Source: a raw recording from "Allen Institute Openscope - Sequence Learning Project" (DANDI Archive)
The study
Head-fixed mice on a running wheel passively watch three 2 s greyscale natural movie clips (A, B, C) while multi-plane two-photon imaging records four visual cortical areas at two depths each. Training sessions repeat A-B-C for 50 min, then give 20 min of random order; random-order sessions with grey screen come before and after training.

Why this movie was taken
It is one of many recordings collected to study sequence learning across areas, not chosen for its content. Awake male mouse 703100 (136 days, Cux2-CreERT2;Camk2a-tTA;Ai93) expresses GCaMP6f in upper-layer excitatory neurons, brighter when a cell fires. Anteromedial visual cortex (AM), 172 µm deep, 67 min into its second recorded training session, in the random-order block after 500 A-B-C repeats. Left: fluorescence. Right: dF/F against each pixel's median in this clip, 0 to +118%; flickering speckle is noise. 161 frames, about 0.37 s apart (4 raw frames averaged), 59.58 s; 1.18 µm per pixel. Motion-corrected and smoothed; single plane; brief events are blurred. Stimuli change about every 2 s (A at 0.8 s, C 2.8, B 4.8); grey starts at 12.9, 14.9, 24.9, 44.9, 50.9 and 52.9 s. The mouse runs throughout (3 s means 21-33 cm/s).

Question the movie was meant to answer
Which cells change brightness, when, and is there any relation to clip identity, clip order, grey screen or running?

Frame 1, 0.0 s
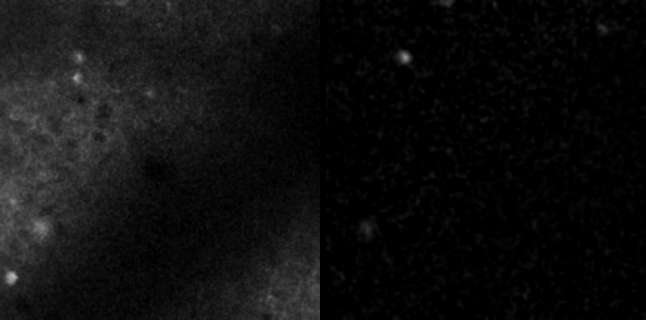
This is layer 2/3 of anteromedial visual cortex, a higher visual area where excitatory neurons combine visual input with signals about running and behavioural state. When one of these neurons fires, calcium enters its soma and GCaMP6f brightens. The signal rises quickly but decays over hundreds of milliseconds, so it reports bursts better than single spikes. After 500 A-B-C repeats, random order can test whether cells follow a clip's content, its expected position, grey screen or locomotion. Each clip comes up eight or nine times in this minute, enough to look for clip preference, but any one transition occurs only a few times, and continuous running offers little contrast.

At this moment activity is sparse, as is typical of layer 2/3. Of two neighbouring bright cells, only the upper one is clearly above its own median, so it has probably fired recently. The larger, blurred body below is weakly raised and may lie partly out of focus, and there are fainter rises at the upper edge and far upper corner. The lower neighbour and the bright cell near the bottom edge show no such rise, so their brightness is mostly baseline, perhaps from strong expression. Dark round gaps in the glowing neuropil are probably indicator-free nuclei, unlabelled cells or small vessels. The broad dark band is probably the shadow of a surface vessel, which limits detection beneath it. Clip B has been on for about 1.2 s, but one sample cannot tie any cell to it.

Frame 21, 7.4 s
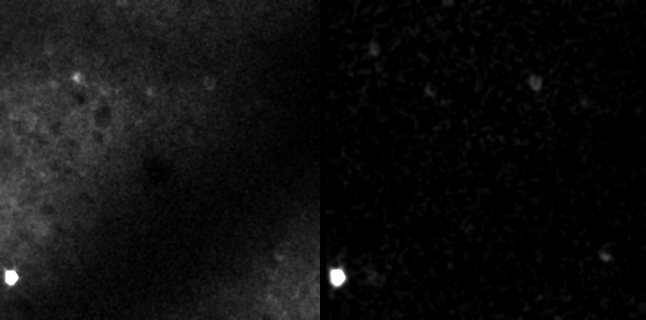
Activity passes between different neurons instead of rising across the population, with one cell dominating. The bright cell near the bottom edge is driven nearly to the display ceiling by 0.4 s, before A starts, and decays over about 2.5 s. It bursts again through 4.1-4.5 s, late in C, decays, and is back at the ceiling from 6.7 s, around the change from B to A. Its bursts thus begin late in both B and C. Its high resting brightness, which I put down to expression, may partly reflect frequent firing lifting its median.

The upper cell of the pair fades over several seconds, slower than one GCaMP6f transient, so its firing tapers or its calcium clears slowly; its lower neighbour stays at its median.

Other cells fire briefly, one after another. After A starts at 0.8 s, a soma at the edge of the vessel shadow rises at 1.1 s and a ring-shaped soma, its nucleus excluding the indicator, peaks at 1.9 s. The ring-shaped cell brightens again at 7.4 s, again about 0.6 s after an A onset. In C, a small soma below the pair peaks at 4.1 s and an elongated one at 4.8 s; in B, a cell at the upper edge peaks at 6.0 s. Cells preferring different moments of different clips would do this, and in V1 natural movies evoke such sparse, timed episodes (PMC8397750). Few repeats have occurred yet, but steady running would not explain this timing.

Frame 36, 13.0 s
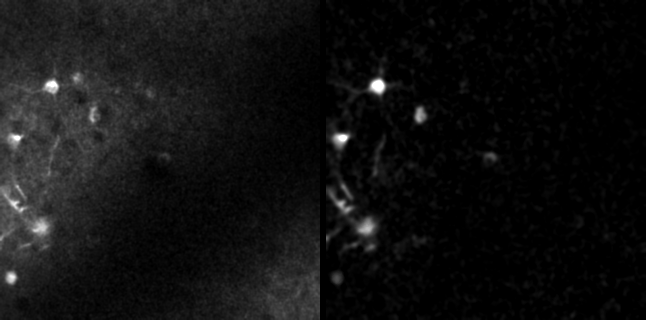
Activity moves from one persistently bursting neuron to a small co-active group. The cell near the bottom edge sags by 8.9 s, is driven hard again at 9.3 s and stays near the display ceiling through 11.2 s, then decays. This spans two A clips, arguing against a single brief feature as its only drive. The ring-shaped cell, with two other upper somata, fires in both: it peaks at 7.8 and 9.7 s, each just under 1 s after an A onset, as at 1.9 s. That makes three A clips out of three, with silence in B and C, so it probably prefers A. Later in the second A, a soma at the upper-left edge fires at 10.1 s.

The elongated soma fires at 12.7 s, near the end of C as at 4.8 s, and so before grey. By 13.0 s an upper soma, two left-edge cells, a cell in the vessel shadow and the large blurred body are bright with it, along with thin dendrites, probably because bursts sent spikes back into them and opened calcium channels. The dendrites beside the blurred body lit faintly at 9.7-10.1 s, when that body also rose, so they are probably its own. Familiar cells and dark gaps stay put, making a depth shift an unlikely explanation.

Grey began at 12.9 s, and this sample averages roughly its first 0.4 s, so a fast response to losing the clip is possible for the cells that were dark at 12.7 s. Shared input or an internal state change also fit; one coincidence cannot separate them.

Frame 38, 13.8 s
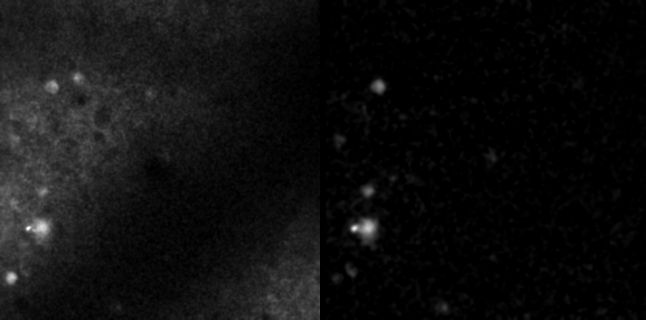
The co-active group is shutting down, but not in step, as would be expected from separate neurons ending bursts at different times. The elongated soma, which fired first, loses its signal by 13.4 s and the upper left-edge cell falls sharply, while the upper bright neuron stays at the display ceiling and only then fades. The large blurred body and the faint cell in the vessel shadow instead peak at 13.4 s. Dendritic signals are nearly gone by 13.8 s; thin processes have little volume and clear calcium quickly.

The elongated soma drops just as steeply as after its 4.8 s event, so its loss is an ordinary GCaMP6f decay after a brief burst and needs no focus drift. Late-C input ending would explain why it leads the decline.

By 13.8 s a new soma brightens above the blurred body, and a compact spot flares beside it, perhaps a dendrite cut in cross-section. These later rises leave enough time for a response to grey onset. Losing clip input could also help silence the group, but spontaneous activity remains possible; continued running does not explain the decline.

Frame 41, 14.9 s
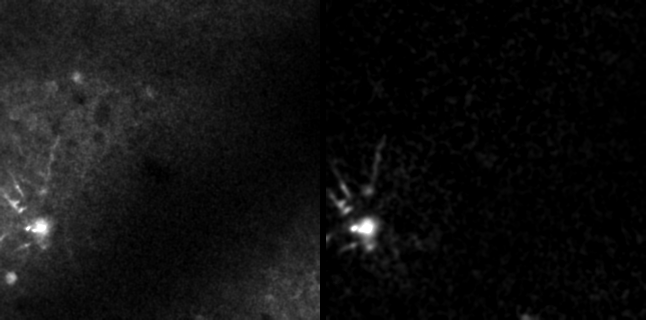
The surviving activity concentrates in one neuron, the large blurred body, which fires a second burst as the rest of the group goes quiet. It dims slightly at 14.2 s, climbs again by 14.5 s and reaches the display ceiling at 14.9 s. Thin processes around it light up over the same two samples, several pointing back toward it. They are the ones that lit with its first rise at 13.0 s and had gone dark by 13.8 s, so they are probably its own dendrites, with spikes travelling back into them and opening calcium channels at the start of each burst. The compact spot stays bright beside it, fitting a proximal dendrite. The new soma of 13.8 s fades, then brightens again beside the base of one process; it may be a second cell or a dendritic segment. Familiar cells remain in place.

The upper neuron decays smoothly, as expected once firing stops. The new burst begins about 1.6 s into grey, before the 14.9 s transition, so neither current clip content nor that transition started it. Internal or recurrent drive is plausible; steady running alone does not explain the timing.

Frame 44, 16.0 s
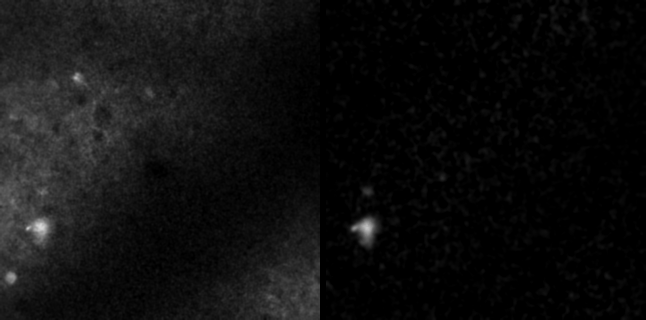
The large blurred body ends its burst and clears calcium, with no other neuron clearly taking over. Its soma and attached compact spot remain near the display ceiling at 15.3 s, then fade together through 16.0 s. This shared decline supports the spot being a proximal dendrite. The soma fades with a time constant of about 1.6 s, slow for GCaMP6f, so firing tapers or this cell clears calcium slowly.

The surrounding processes fall steeply by 15.3 s and are gone by 15.6 s, as they were soon after its first burst. They light while the soma is still rising and go dark once it stops, as fast clearance from thin dendrites predicts.

The upper spot flares at 15.3 s, when the processes are already fading, and is faint again by 15.6 s. Its timing differs from that of the body and its dendrites, so it is more likely a brief burst in another small cell.

Grey continues across the 14.9 s slot boundary, so no obvious visual change explains the decline. The quiet field during running also argues against locomotion alone driving these cells strongly.

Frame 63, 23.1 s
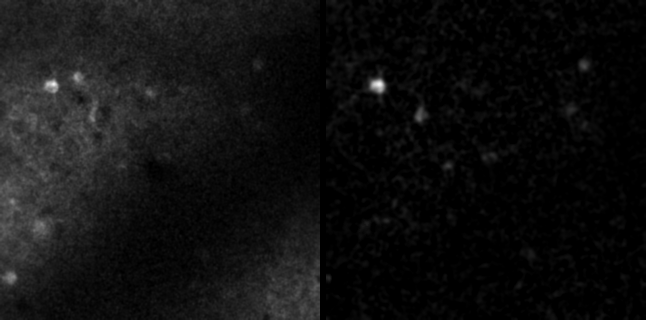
Clips returned at about 16.9 s without a broad response, but single layer 2/3 neurons now fire at set moments of particular clips. The elongated soma beside a dark gap peaks at 18.6 and 22.7 s, each about 1.8 s into C, as at 4.8 and 12.7 s; it has now fired near the end of all four C clips. The small soma below the opening pair rises at 17.9 s and weakly at 22.0 s, about 1 s into C. In B, the upper-edge cell fires at 19.7 s, about 1 s in as before, followed by a far-corner soma from 19.7 to 20.9 s. The ring-shaped cell and its partners stay silent throughout, and no A is shown, which fits their preference for A.

The large blurred body keeps decaying through 18.2 s, starts a new burst by 18.6 s, before the change to B, and peaks at 19.0 s with its dendrites and a left-edge cell. It then fades more slowly than its partners, and its compact spot barely lights, weakening the proximal-dendrite reading.

At 23.1 s an upper soma fires strongly, within about 0.4 s of B's onset. It also rose shortly after the B onsets at 4.8 and 18.9 s, so a fast response to B is possible, although spillover from late C cannot be excluded. This shifting membership reflects selective input, not a uniform drive from running.

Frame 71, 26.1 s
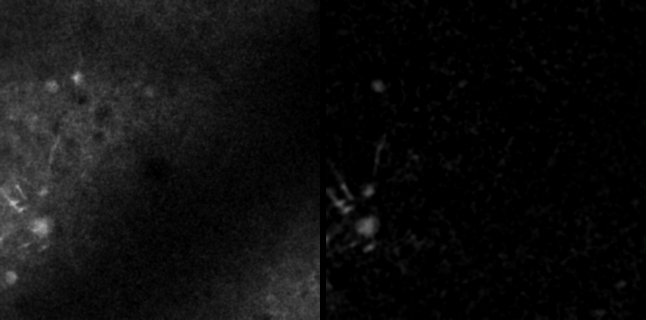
Grey starts at 24.9 s and a few cells fire with it. The upper soma is strongly active through 23.5 s, soon after B's onset, and has decayed to its ordinary resting brightness by 24.2-24.6 s. It starts a second burst in the sample containing grey onset and reaches the ceiling at 25.3 s, so these are two bursts. The cell at the lower left edge peaks with it at 25.3 s, as does the small soma above the blurred body. The first two also rose at the 12.9 s grey onset, so a response to grey or to losing the clip is plausible; late-B input could contribute to the earliest rise. Both then decay as GCaMP6f should after a short burst.

The large blurred body fires again at 26.1 s, with the same dendrites lighting around it as at 13.0, 14.9 and 19.0 s, about 1.2 s into grey. This resembles its 14.9 s event, also within grey, so a delayed response to losing the clip is possible, but it also fired around the change from C to B at 19.0 s.

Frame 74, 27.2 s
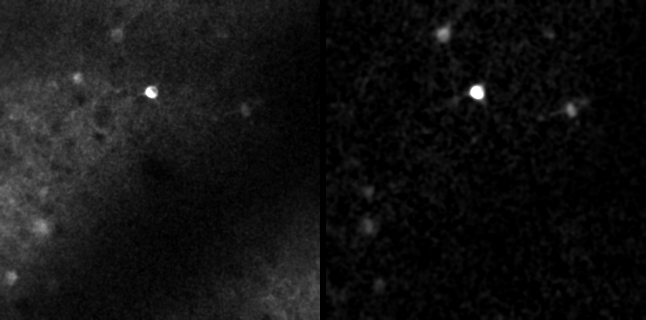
The field thins during grey, then a new group fires together as clip A returns at about 26.9 s. The large blurred body peaks at 26.1-26.4 s and fades through 27.2 s, as its burst ends. The small soma above it flares strongly at 26.4 s while the body's dendrites dim, so it is probably a separate cell. The upper soma is almost gone by 26.4 s.

At 27.2 s the neuron at the edge of the vessel shadow jumps to the display ceiling. Its faint outline was already there at 26.8 s, so real firing explains this better than a focus shift. Two others brighten with it, one with short processes. This is the first A since 8.9 s, and the shadow-edge neuron also rose, much more weakly, about 0.3 s after the A onsets at 0.8 and 6.8 s. A fast visual response to the opening of A is therefore the best explanation; the size of the response varies widely. The 16.9 s return evoked nothing like it, but that clip was C, so the difference fits clip identity. Expected timing or the change from grey could add to its strength.

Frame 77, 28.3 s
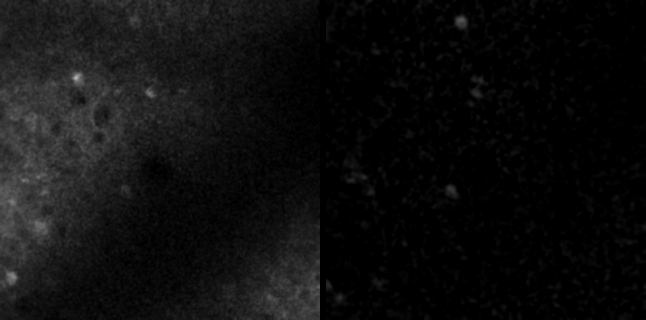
Activity is handed from one set of A-responsive neurons to the next within the same clip. The neuron at the vessel-shadow edge stops bursting and clears its calcium: it is still near the display ceiling at 27.6 s, falls sharply by 27.9 s and is almost at its median by 28.3 s. This smooth decline, with a time constant of about 0.4 s, fits GCaMP6f decay after a brief burst at clip onset instead of drive lasting the whole clip.

Its 27.2 s partners fade sooner. By 27.6 s a soma with radiating dendrites appears to the upper left, with two fainter cells flanking the burster, one of them the ring-shaped cell; these persist at 27.9 s, and two different weak cells appear at 28.3 s. The ring-shaped cell and the other two lit together at 1.5-1.9, 7.4-7.8 and 9.3-9.7 s, each time 0.6-1.0 s after an A onset. The turnover is therefore best read as neurons tuned to successive moments of A; recurrent input could help pass activity along. The dendrites disappear before their soma, as expected from faster clearance in thin processes. Running continues without a shared rise.

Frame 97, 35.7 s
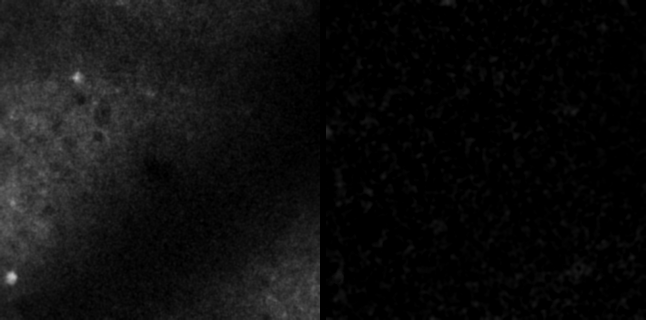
Activity keeps passing between small groups of layer 2/3 neurons tied to particular clips, then the field falls almost silent by 35.7 s although clips and running continue. Around the change to B at 28.9 s, the upper cell of the opening pair and its neighbour begin to fire, and by 29.4 s they are bright with fine processes. The neighbour and the processes clear within about 1.5 s, but the pair cell fades through 32.0 s with a time constant of about 1.5 s, as slowly as at the start of the movie. The far-corner soma fires at 30.2-30.9 s, late in B as before. The two C cells stay silent in the C at 30.9 s, so their responses are not guaranteed.

The bottom-edge neuron is at the display ceiling by 32.8 s, late in C and before A starts at 32.9 s, with dendrites radiating from it. It is partly decayed at 34.6 s and near its median by 35.7 s, yet remains visibly bright, so strong resting fluorescence explains its baseline better than frequent firing.

A then replays its order: the shadow-edge neuron at 33.1 s, the ring-shaped cell and its partners at 33.5-33.9 s, and a triangular, probably pyramidal soma at 34.6 s, about 1.7 s in, as late in the previous A at 28.3-28.7 s. This supports timing within clip A, not just onset.

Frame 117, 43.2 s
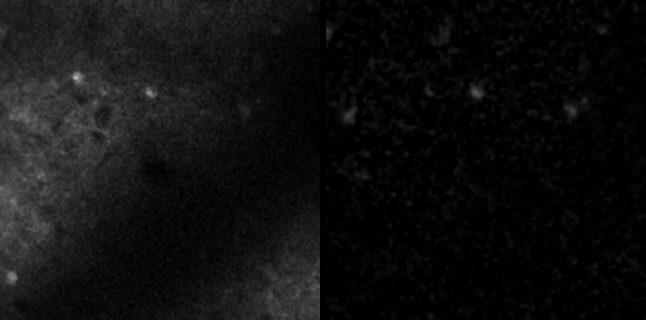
Clip A now drives its own group of neurons in order, three times in this interval. Before that, the large blurred body fires midway through B: its dendrites light at 36.1 s, its soma peaks at 36.5 s and is fading by 36.9 s, so clip A did not start it.

A starts at 36.9, 38.9 and 42.9 s. About 0.3 s later the shadow-edge neuron rises, moderately at 37.2 s, to the display ceiling at 39.1 s and weakly at 43.2 s. At 37.6 and 39.5-39.8 s the ring-shaped cell and its two partners follow, and a soma at the upper-left edge fires at 38.0 s, about 1.1 s into A. At 39.1-39.5 s branching dendrites beyond the vessel shadow and a left-side cell join in. All are near baseline by 40.6 s, fitting short bursts followed by GCaMP6f clearance. The group at 43.2 s looks different from that at 39.5 s mainly because it is caught earlier in the clip: its members are the first responders of 27.2 s. During the B between them these cells are silent and the far-corner soma fires instead.

This recurrence, after different preceding clips, supports tuning to moments of A. The strength of the first response varies severalfold, perhaps with internal state or recent history. Steady running does not explain the quiet between.

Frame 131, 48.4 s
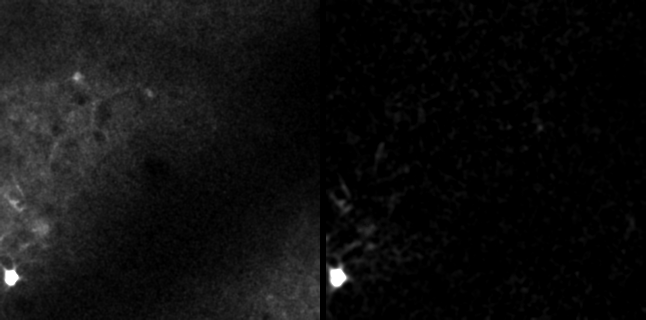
A finishes its sequence, grey recruits a left-edge cell, and the bottom-edge neuron bursts strongly once C is on. After the 43.2 s group fades, the ring-shaped cell and its partners peak at 43.6 s, dendrites beyond the vessel shadow light through 43.9 s, and the triangular soma fires at 44.7 s, about 1.7 s into A as before.

The lower left-edge cell begins to rise in the sample around grey onset at 44.9 s and peaks at 45.4 s, with the upper soma more weakly. Both also fired at the 12.9 and 24.9 s grey onsets, so a fast response to grey, or to losing the clip, is now well supported for the left-edge cell. As it fades, the small soma above the blurred body flares at 46.5 s, as it did late in the 24.9 s grey. The large blurred body shows no comparable burst, weakening the idea that grey reliably drives it.

C starts at 46.9 s. The small soma below the opening pair peaks at 48.0 s, about 1 s in, its usual time. The bottom-edge neuron is already strongly raised then and at the display ceiling by 48.4 s. It also fired late in C at 4.5 and 32.8 s but not in the C clips at 16.9 and 20.9 s, so any preference is unreliable. Fine processes near it brighten from 47.7 s, just before its soma, and probably include its own dendrites.

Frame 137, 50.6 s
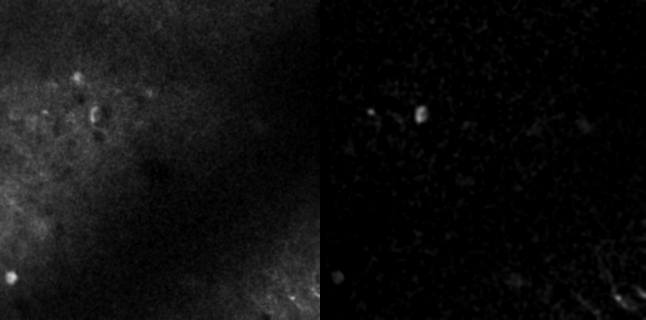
The bottom-edge neuron stops bursting and clears its calcium while C plays again and the C-responsive cells repeat their order. Its soma falls steadily from the display ceiling to near its median by 50.6 s, so the second C does not visibly re-drive it. The decline has a time constant of about 0.9 s, much as after its earlier bursts, so slow clearance in this cell explains it without tapering firing. The dendrites nearby vanish by 48.8 s while the soma is still very bright, fitting fast dendritic clearance.

The elongated soma is weakly active at 48.8 s, near the end of the first C. In the second, the small soma below the opening pair fires at 49.9 s with a descending process, about 1 s in, and the elongated soma follows at 50.6 s, about 1.7 s in, as a crescent beside its dark gap. The same pair fired in this order in C at 4.1 and 4.8 s. Late-C content therefore explains the 50.6 s rise better than anticipation of grey.

Dendrites beyond the vessel shadow appear at 49.2 s, fade by 49.9 s and return in the same pattern at 50.3-50.6 s. Repeated firing of a cell outside this plane could explain this; they also lit during A, so they are not specific to one clip.

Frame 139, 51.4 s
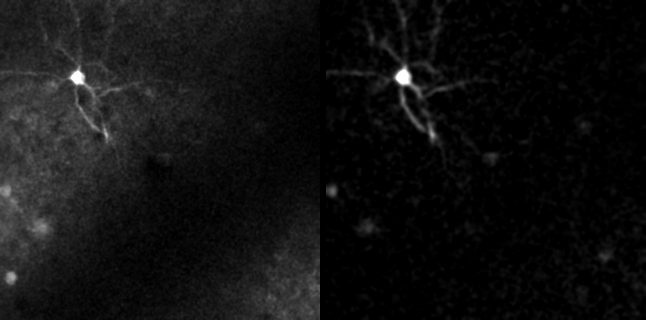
One layer 2/3 neuron fires a strong burst just as grey begins, and calcium rises through its soma and dendrites together. This upper soma was at its median at 50.6 s though visible at rest. It and its descending dendrites brighten at 51.0 s, and by 51.4 s the soma is at the display ceiling, with thin branches radiating from it. These visible connections are the clearest support so far for back-propagating spikes opening dendritic calcium channels, though dendritic input could contribute.

The first rise falls in the sample that straddles grey onset at 50.9 s, so it cannot be placed before or after it. The lower left-edge cell rises in the same sample, as at the three earlier changes from a clip to grey, and a cell in the vessel shadow lights as it did at 13.0 s. A shared response to losing the clip is thus possible, but the bursting neuron itself was silent at all three earlier grey onsets, so internal drive or late-C input fits it equally well.

The elongated soma fades by 51.4 s as fast as after its other bursts. The large blurred body rises briefly at 51.0 s, lighting its dendrites, which are dark again by 51.4 s while the left-edge cell beside them stays bright. These separate time courses need no depth shift.

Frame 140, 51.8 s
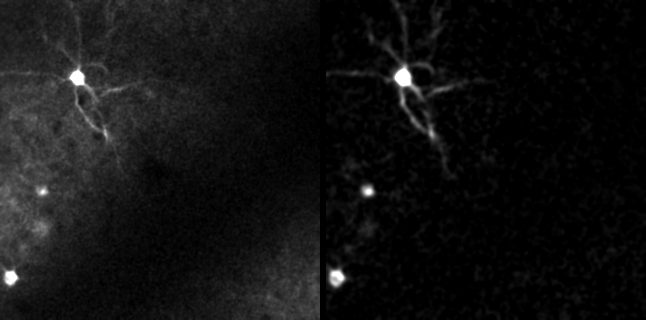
The upper neuron keeps firing through grey while the bottom-edge neuron joins it with a burst of its own. The upper soma stays at the display ceiling and its thin branches, which should clear calcium quickly, remain bright, so spikes probably continue to invade them. The signal in the descending dendrite now extends further from the soma, probably through stronger calcium entry.

The bottom-edge neuron, near its median at 51.4 s but visible at rest, now reaches the ceiling except for a dimmer centre, probably its indicator-poor nucleus. This rise, 0.5-0.9 s into grey, allows a response to losing the clip, but the cell did not burst after the 12.9, 24.9 or 44.9 s grey onsets, so recurrent or internal drive is as likely.

The small soma above the blurred body also flares. It has now fired in every grey period of the movie, though also in some clips, so it may favour the absence of a clip. The left-edge cell fades at the same time, as it did soon after the other grey onsets.

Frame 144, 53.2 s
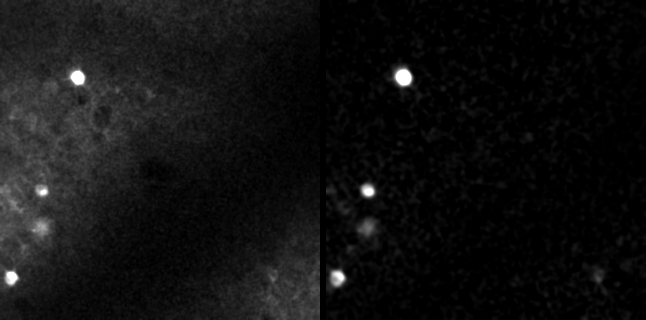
Three layer 2/3 neurons stay active deep into grey, so their firing no longer needs a current clip. The upper soma remains at the display ceiling, and the part of it that saturates grows until 52.5 s and then starts to shrink. Its dendrites stay bright through 52.5 s, consistent with continued spike invasion, then fall together by 52.9 s and are nearly gone by 53.2 s. The soma begins to decline just as its branches darken, so firing probably stopped or tapered at about 52.5-52.9 s, after roughly 1.5 s, with fast clearance from thin dendrites and slow clearance from the soma.

The bottom-edge neuron dims through 52.5 s, then climbs to near the ceiling by 53.2 s, a second burst. The small soma above the blurred body peaks at 52.1 s, weakens until 52.9 s, then also recovers. The large blurred body starts a weaker burst at 52.9 s, and its dendrites flash with that rise. These different time courses favour separate bursts. Grey simply continues across the 52.9 s boundary, and the bottom-edge neuron's second rise starts around it, so internal or recurrent drive fits better than a visual trigger, although expected slot timing remains possible.

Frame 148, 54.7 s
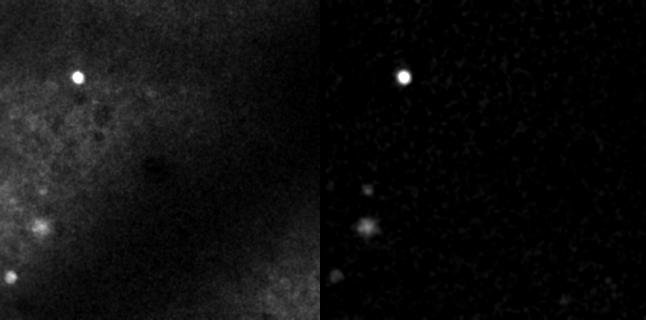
Calcium clears from two of the active layer 2/3 neurons during continued grey, while the large blurred body fires in steps. The bottom-edge neuron falls smoothly from near the ceiling toward its median by 54.7 s, as expected after a burst ends. The upper soma still saturates the display, but its saturated area keeps shrinking, so it is decaying slowly with its dendrites dark.

The blurred body, already weakly raised by 52.9 s, dips at 53.6 s and rises again at 54.0 s, more strongly, remaining raised at 54.7 s. Its first rise comes about 2 s into grey and the second about 3 s, against about 1.2 s for its 26.1 s event, arguing against a fixed-latency response to losing the clip; no visual change explains it. Its dendrites light at 54.0 s and are almost gone one sample later while the soma stays bright, the same pattern as in its earlier bursts.

The small soma above it dims through 54.0 s, recovers at 54.4 s and dims again, no faster than other small cells here decay, so it probably fires in short repeated bursts. Running continues throughout and does not explain these diverging time courses.

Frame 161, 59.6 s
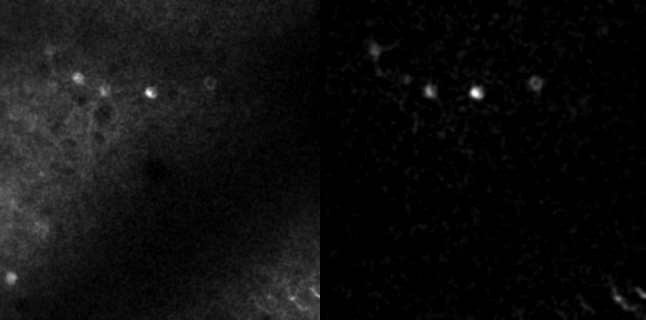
Layer 2/3 gives no broad response when clips return at about 54.9 s; instead each clip calls up its own few cells once more. C comes first: the small soma below the opening pair fires at 55.9 s, about 1 s in, with a thin process, the bottom-edge neuron bursts through 56.2-56.6 s, and the elongated soma follows at 56.6-57.0 s. The bottom-edge neuron has now fired in the second half of C several times, but it skipped the C clips at 16.9, 20.9 and 48.9 s. In B, the upper-edge and far-corner cells brighten again. A starts at 58.9 s: the shadow-edge neuron is near the ceiling at 59.2 s, and by 59.6 s the ring-shaped cell, its neighbour, the soma with processes and dendrites beyond the vessel shadow have joined it, in their usual order.

The ring-shaped cell has thus fired in all nine A clips and in no B, C or grey, whichever stimulus came before. That is clip tuning, not a general onset response.

The upper soma decays smoothly from the display ceiling to near its median by 58.8 s, straight through the return and the next change, with a time constant of about 1.8 s and no sign of renewed drive. The blurred body fades by 57.3 s. Running alone explains none of these bursts.

